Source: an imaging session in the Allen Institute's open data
# A motor cortex neuron that earned water in step with its neighbours

A thirsty mouse could pull a water spout towards its mouth with the activity of one neuron in its motor cortex. It brought the spout in 43 times in a row, then failed eight of its last ten trials. That looks like a skill mastered and then abandoned, but the cells show little sign of either.

The chosen neuron rose and fell with its neighbours in slow bouts that were present before the task began, and it added little when the task became harder. The late failures came mostly from a fading image, while the neuron carried on as before. What the session does reveal is how a small patch of upper motor cortex is organised around waiting, licking and drinking, including one cell that runs seconds behind the rest.

## The circuit and the experiment

Layer 2/3 of motor cortex combines input from sensory cortex and thalamus with its own recurrent connections, and feeds the deeper neurons that send commands out of cortex. A brain-computer interface gives one of its cells, the conditioned neuron, a direct effect on the world. In other work with this task, mice raised that neuron's activity over tens of trials while most nearby cells changed little (Daie and colleagues, bioRxiv, 2026).

Here, 25 hand-picked cells were followed by two-photon calcium imaging, 150 µm deep in the primary motor cortex of a 12-week-old male mouse. The mouse carried a Cas9 gene, but the records name no gene edit, indicator or cell type, and do not say how much training came before. The cells were imaged for 104 s at rest, then for 11.5 minutes across 60 trials.

A tone opened each trial with the spout 7 mm from its final position. The brighter the conditioned neuron, above a fixed threshold, the faster the spout advanced. If it arrived within 10 s, a lick released water. After a pause of 3 s, and once the neuron had briefly quietened, the spout withdrew for the next trial. The experimenter made the task harder in three steps, so that from trial 17 the same brightness moved the spout about 2.4 times more slowly than at first. "Easy trials" below are trials 1 to 16. "Hard trials" are trials 17 to 43, which had the final setting and preceded the first failure.

Activity is given as fluorescence in percent above each cell's own running baseline. "Neighbours" means the average of 23 cells, leaving out the conditioned neuron and the late-running cell.

## The conditioned neuron rides a shared signal

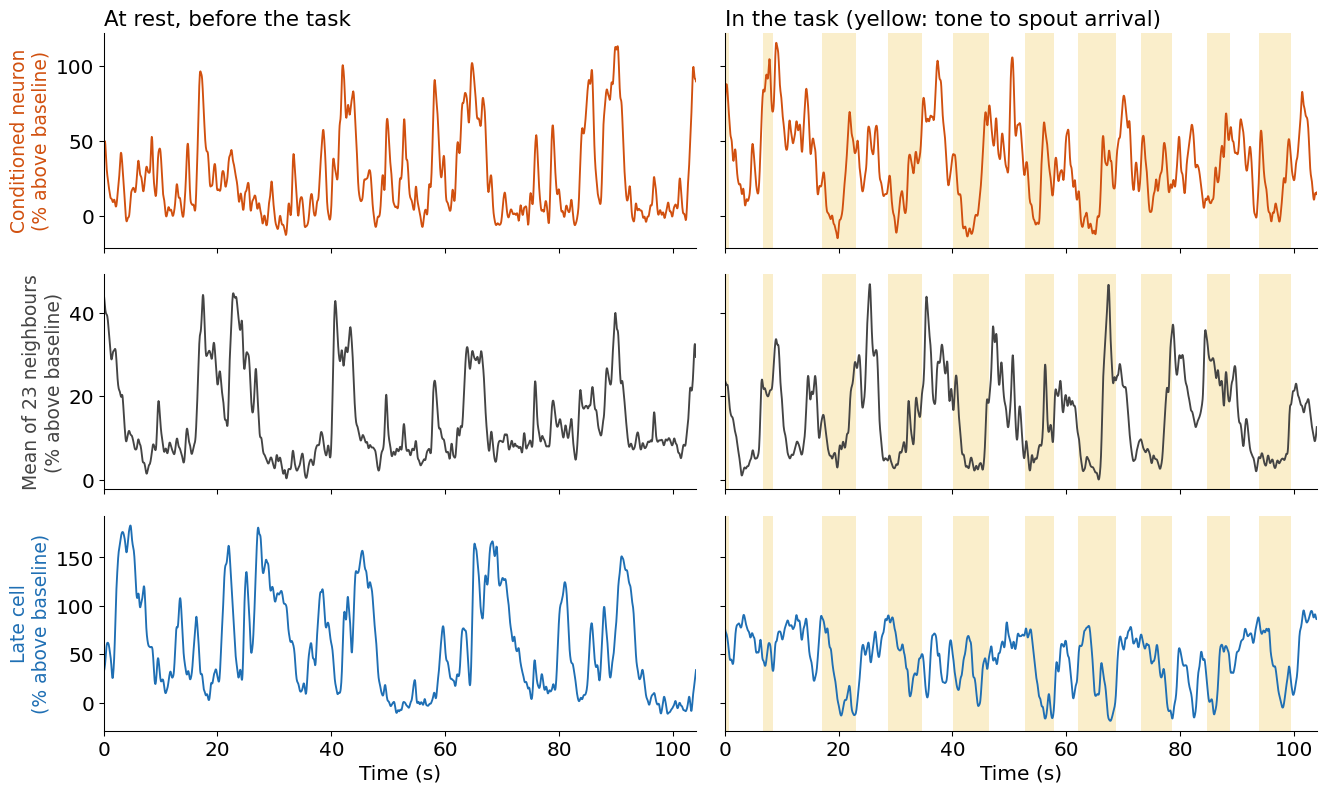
At rest, the cells switched together between quiet spells and bouts of activity lasting about 3 to 11 s. The conditioned neuron averaged 52% above baseline during these bouts and 15% between them. One common pattern accounted for 36% of the variance across all 25 cells at rest, and 40% in the task.

The task hardly altered which cells went together. The average correlation between two cells was 0.30 at rest and 0.33 in the task, and across the 300 pairs the strength of coupling at rest predicted its strength in the task (r = 0.72). A weighted sum of the other cells, fitted only at rest, tracked the conditioned neuron through the first 43 trials with a correlation of 0.60, where misaligned traces rarely exceeded 0.14. The neuron did not break away as the task got harder: the match rose from 0.50 in the easy trials to 0.65 in the hard ones.

Some of this sharing could be background glow from surrounding axons and dendrites. Removing the signal common to five weakly active cells lowered the average task correlation to 0.18, but left the similarity between rest and task intact. Correlations were also undiminished at moments when the image was still.

The likely source is common input that follows movement or arousal. Neither body movement nor pupil size was available, so this is an inference. Whatever the source, it carried about a third of the neuron's variance, so rewarding this neuron partly meant rewarding a state of the local network.

## The circuit dips during the wait and stays active after water

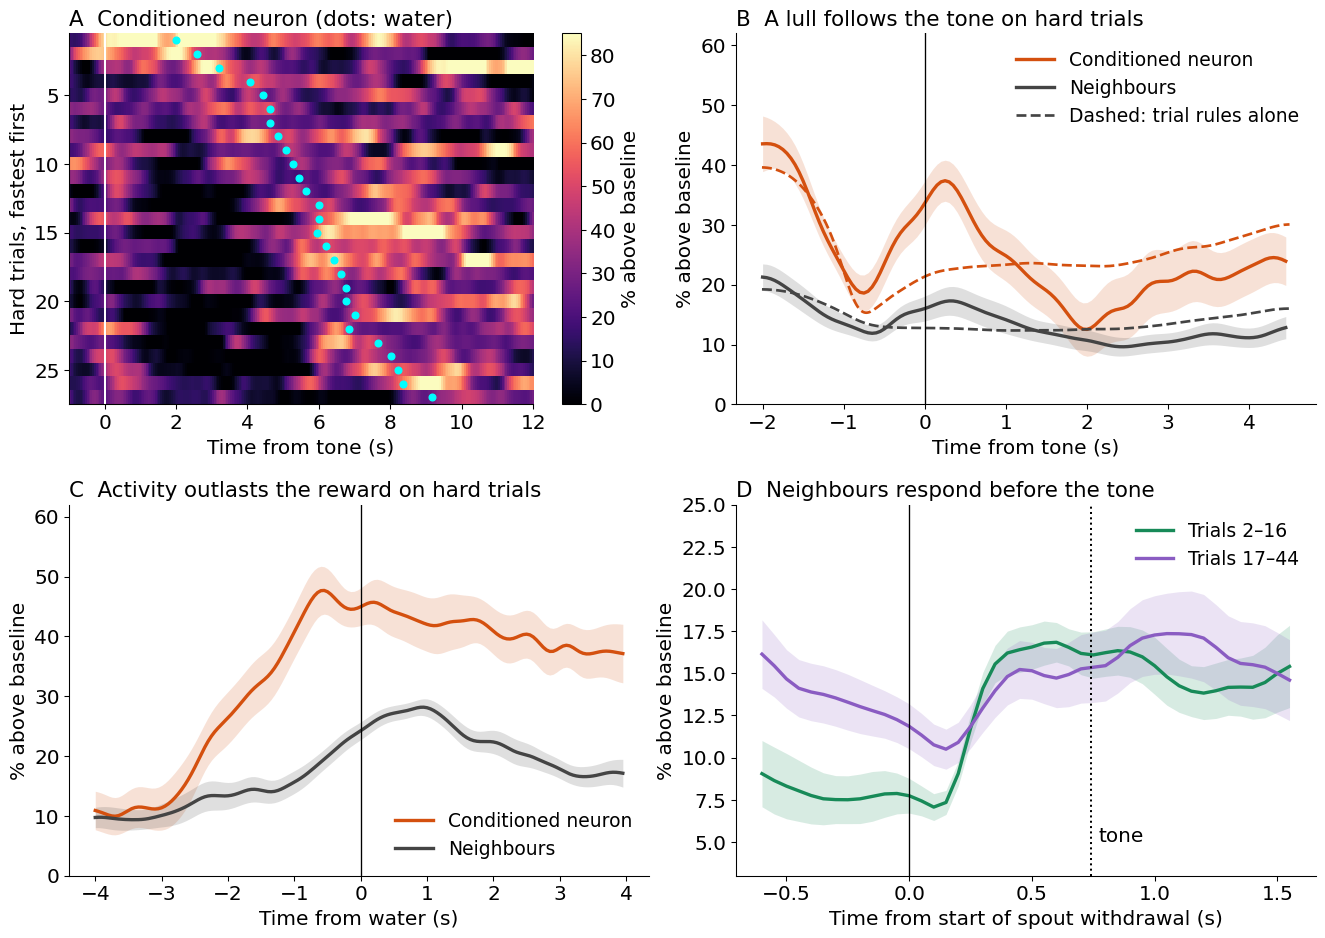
On hard trials, after a brief peak around the tone, the circuit sank into a lull (panels A and B; shaded bands are standard errors). Between 1.5 and 3.5 s into the trial the conditioned neuron averaged 18% above baseline, against 30% at arbitrary times. Its neighbours averaged 10% against 16%.

Activity recovered as the spout drew close and stayed high after the water (panel C). In the 2 s following reward, 16 of the 25 cells were significantly above their usual level and one was below. The conditioned neuron averaged 27% while it controlled the spout and 38% in the interval that followed. On the short easy trials the order was reversed, at 35% and 27%.

The rules create much of this pattern, because trials tend to end during a bout and cannot start until it subsides. Scrambled traces, with the same slow fluctuations but no link to the task, gave 27% within trials and 36% between them when run through the hard rules. The neuron's higher activity between trials therefore needs no further explanation (p about 0.2).

The rules account for only about half of the lull (dashed lines in panel B). They predict 24% for the conditioned neuron and 13% for its neighbours, and both fell lower (p about 0.03, for a window chosen after seeing the data). The remainder may be the natural trough after drinking, or the mouse may hold still while the spout approaches.

Waiting cost little in either case. The neuron's baseline sat about 14% above the threshold, so the spout crept forward at 0.5 mm/s even when the cell was quiet. Success needed an average of only 0.7 mm/s.

## A harder task drew little extra from the neuron

The harder setting tripled the median time to arrival, from 2.0 to 5.9 s. The conditioned neuron did not make up the difference. Its mean brightness stayed within about 1% across trials 1–16, 17–30 and 31–43. In the last second before arrival it stood at 42% on easy trials and 45% on hard ones (p = 0.85). At most three other cells changed their activity in that second, all at the margin of significance.

The neuron did look like a leader. It reached half its rise 1.1 s before the first lick, the earliest of the strongly modulated cells. But any cell that drives the spout must tend to be active just before the spout arrives. Imaginary trials run on its resting activity, with no spout or reward, ended in a burst of much the same size (48%). Its lead is thus no evidence of intent. That resting activity would also have won about 77% of trials at the hardest setting, although more slowly, with a median of 8.0 s.

Two observations leave room for learning. Arrival times shortened from 7.0 s in trials 17–21 to 4.6 s in trials 36–40. This only regained lost ground, however, since the neuron's activity from the easy stage would already have taken about 4.5 s at the hardest setting. The next three trials took about 8 s each, just as the image began to fade, which erased the overall trend. The neuron was also 18% brighter in the task than at rest, the second largest gain of any cell, against a median of 6%. That gain was mostly a raised baseline and was already there in the easy trials, so it could reflect engagement, earlier training or a small change of focus.

The steady growth reported by Daie and colleagues is not evident here. A plausible reason is that an unbroken run of successes gave the circuit little cause to change.

## The departing spout rouses the circuit before the tone

The spout began to withdraw about 0.74 s before each tone, and the cells responded to that earlier event (panel D above). In trials 2–16 the neighbours jumped from about 7% to 16% above baseline, starting roughly 0.2 s after withdrawal began. The tone then added almost nothing to them: half a percentage point, averaged over trials 2–44. The conditioned neuron gained about 5 points more.

Because withdrawal waited for a quiet moment, some rebound was inevitable. Yet nine of the 25 cells, including the conditioned neuron, rose significantly more than they did after similarly quiet moments elsewhere. The neighbours exceeded the level predicted from their preceding activity on 34 of 43 withdrawals.

The response weakened as the session went on. The excess was 7.6 percentage points in the easy trials and 2 to 3 in the later ones. The harder setting also loosened what counted as quiet, so the spout then left sooner after the reward, while the cells were still active. Both groups of trials reached about the same level. After failed trials, when withdrawal did not wait for quiet, the neighbours were already at 17% and showed no rise at all.

Withdrawal may switch the network into an active state, and have little effect if it is already there. Habituation fits at least as well, since the response tracked trial number as closely as it tracked preceding activity. The trigger might be the sound of the motor, a touch on the whiskers or the mouse's own reaction.

## Some cells follow the first lick, and one may follow the water

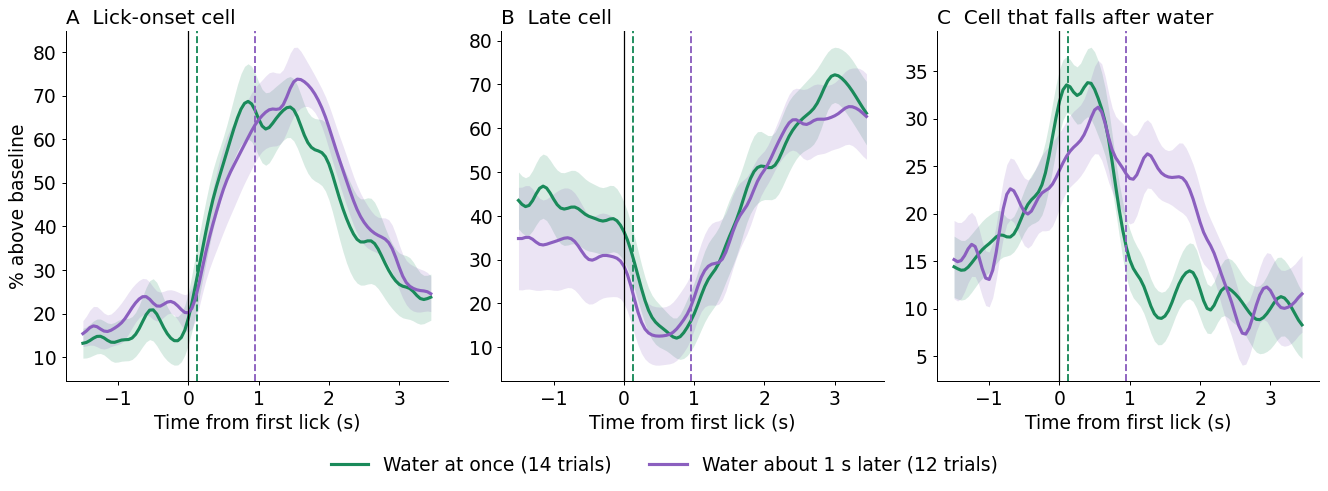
The mouse did not wait for the spout to stop. On all 27 hard trials its tongue made contact before arrival, by a median of 0.46 s, with about 1 mm still to travel. Any earlier licks that missed the spout went undetected. Across the 42 rewards in the first 43 trials, the gap between first lick and water ranged from nothing to 1.2 s. That gap separates the act from its outcome (dashed lines mark the water).

Twelve cells rose significantly at the first lick and two fell. The 13 most strongly modulated cells came on in a repeatable order spanning more than 2 s (rank correlation 0.90 between alternate trials).

One cell had an especially sharp onset (panel A). It rose by 33 percentage points on average, increased on 37 of 42 trials, and reached half height 0.5 s after the first contact. That time barely depended on the water, shifting by 0.09 s for each second of delay. Averaged around reward, it would have passed for a reward cell. It rose by more than 20 points in only 4 of 23 unrewarded lick bouts, but these typically held three or four licks, against 12 in a drink, and two of the three long ones drove it fully. It may simply follow the start of sustained licking. Its response became unreliable after trial 43, whether or not water came.

Another cell rose before the lick and stayed up until about 0.8 s after the water came (panel C). Its fall shifted by 0.96 s for each second of delay (95% interval 0.39 to 1.55). It might carry an expectation that water ends, or follow the change from reaching with the tongue to swallowing. This result is tentative. It was the only clear case among seven cells examined, and nearly all the shortest delays came from easy trials. Within hard trials alone the shift was about 0.5 s per second and not significant.

Licking shifted the brain by about 3 µm, which could imitate a response. However, the lick-onset cell stood at 46% during licking and only 8% during similar sideways shifts without licking. Brief movements in depth are harder to exclude.

## One cell runs seconds behind the rest

In the task, 23 of the 25 cells tracked the population with a lag of about 0.1 s or less. One lagged by about 1.5 s. The remaining one, blue in the first figure, lagged by much more. At rest it was unrelated to its neighbours at the same instant (r = 0.05) but closely followed what they had done 2 to 4 s earlier (r = 0.60 at 4 s). In the task it was weakly opposed to them at the same instant (r about −0.2) and followed them by 2.8 s (r = 0.37). Neither delayed match was reached by traces shifted to unrelated times.

This late cell was most active when a bout ended. It averaged 73% during six resting bouts and about 130% in the 2 s after them, rising in all six. In the task it dropped from 38% to 20% at the first lick, whether or not water had come, and then climbed to 64% between 2 and 4 s after the reward (panel B above).

A sluggish calcium signal would not explain this, because the cell's steepest fall came a median of 0.2 s after the first lick. Sideways image shifts without licking barely lowered it, although movement in depth could contribute to that fall. Its delay also existed at rest, so it did not need the task.

Suppression during movement is well known in motor cortex. About half of layer 2/3 neurons in whisker motor cortex reduce their firing as whisking starts (Sreenivasan and colleagues, Neuron, 2016), and some deep output neurons quieten during self-paced movement (Schiemann and colleagues, Cell Reports, 2015). One guess is that this cell receives both fast inhibition and slower excitation during a bout, so that it fires most once the inhibition lifts. The recording cannot tell whether it is itself excitatory or inhibitory.

## The neuron kept working as its signal faded

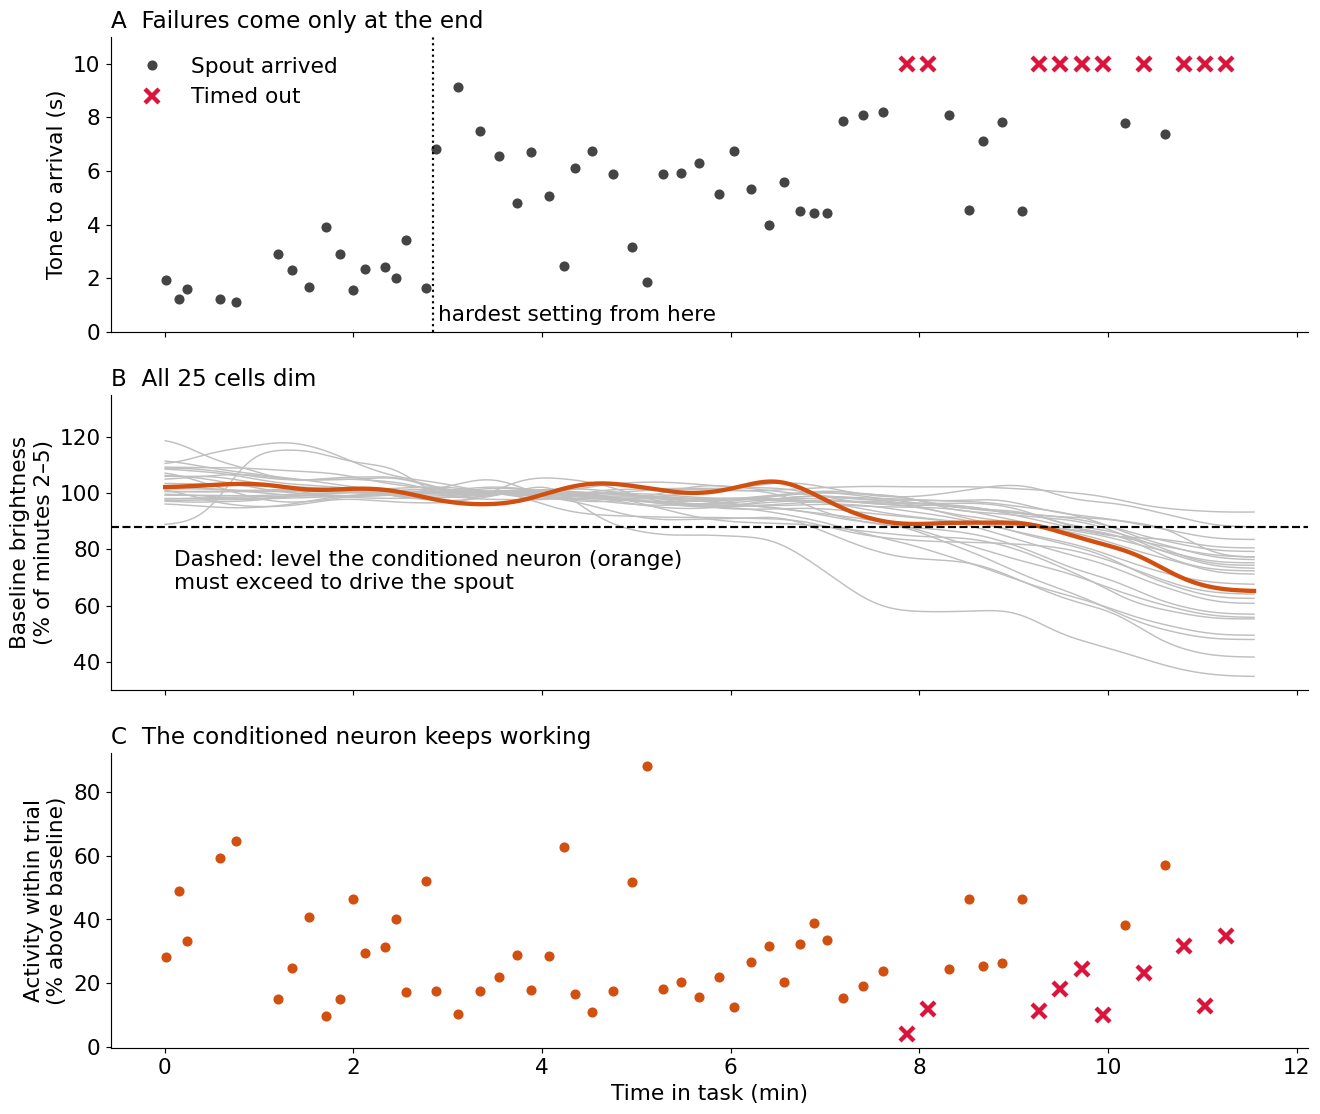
From about the seventh minute the whole field grew dimmer. By the final minute every cell had lost baseline brightness, by a median of 27% and a range of 6% to 63%. The conditioned neuron lost 34%. The interface responded to absolute brightness, so it treated this as a loss of activity. Just after the ninth minute the neuron's baseline sank below the threshold, and in the last ten trials the spout's creep during quiet moments slowed from 0.5 to 0.2 mm/s.

Relative to its own baseline, the neuron was as active as before. It averaged 26% within trials 44–60, against 27% in the preceding hard trials. The mouse also still wanted water, collecting it on all seven late trials in which the spout arrived.

Replaying the recorded trace through the rule that moved the spout reproduced 43 of the 44 outcomes at the final setting. Correcting it for the typical dimming of the other cells turned eight or nine of the ten failures into successes, and a more cautious correction rescued six. Dimming was not the entire cause: in the first two failures the neuron really was quiet, at 4% and 12%.

Failure did not measurably spur it on. In the first 3 s of a trial it averaged 27% after a failure and 23% after a success (nine and eight trials, p = 0.67). The neighbours did rise after eight of the ten timeouts, when the spout stopped, but a rebound from the quiet that caused the failure could explain that.

The fading was probably optical. It began after minutes of stability, affected even weakly active cells, and came with only about 2 µm of sideways drift and no clear change in a coarse estimate of depth. Loss of the water between the lens and the brain's window would fit, but this is a guess.

## What this session adds

These observations come from 25 selected cells in one mouse, and the single-cell examples show what exists, not how common it is. They describe a circuit with a stable pattern of shared activity, roused by the spout leaving and by the approach of a drink, within which individual cells keep distinct timing. The interface drew on that pattern without visibly reshaping it. The early success asked little more of the neuron than it already did at rest, and the late failure came largely from its baseline brightness sinking past a fixed threshold.

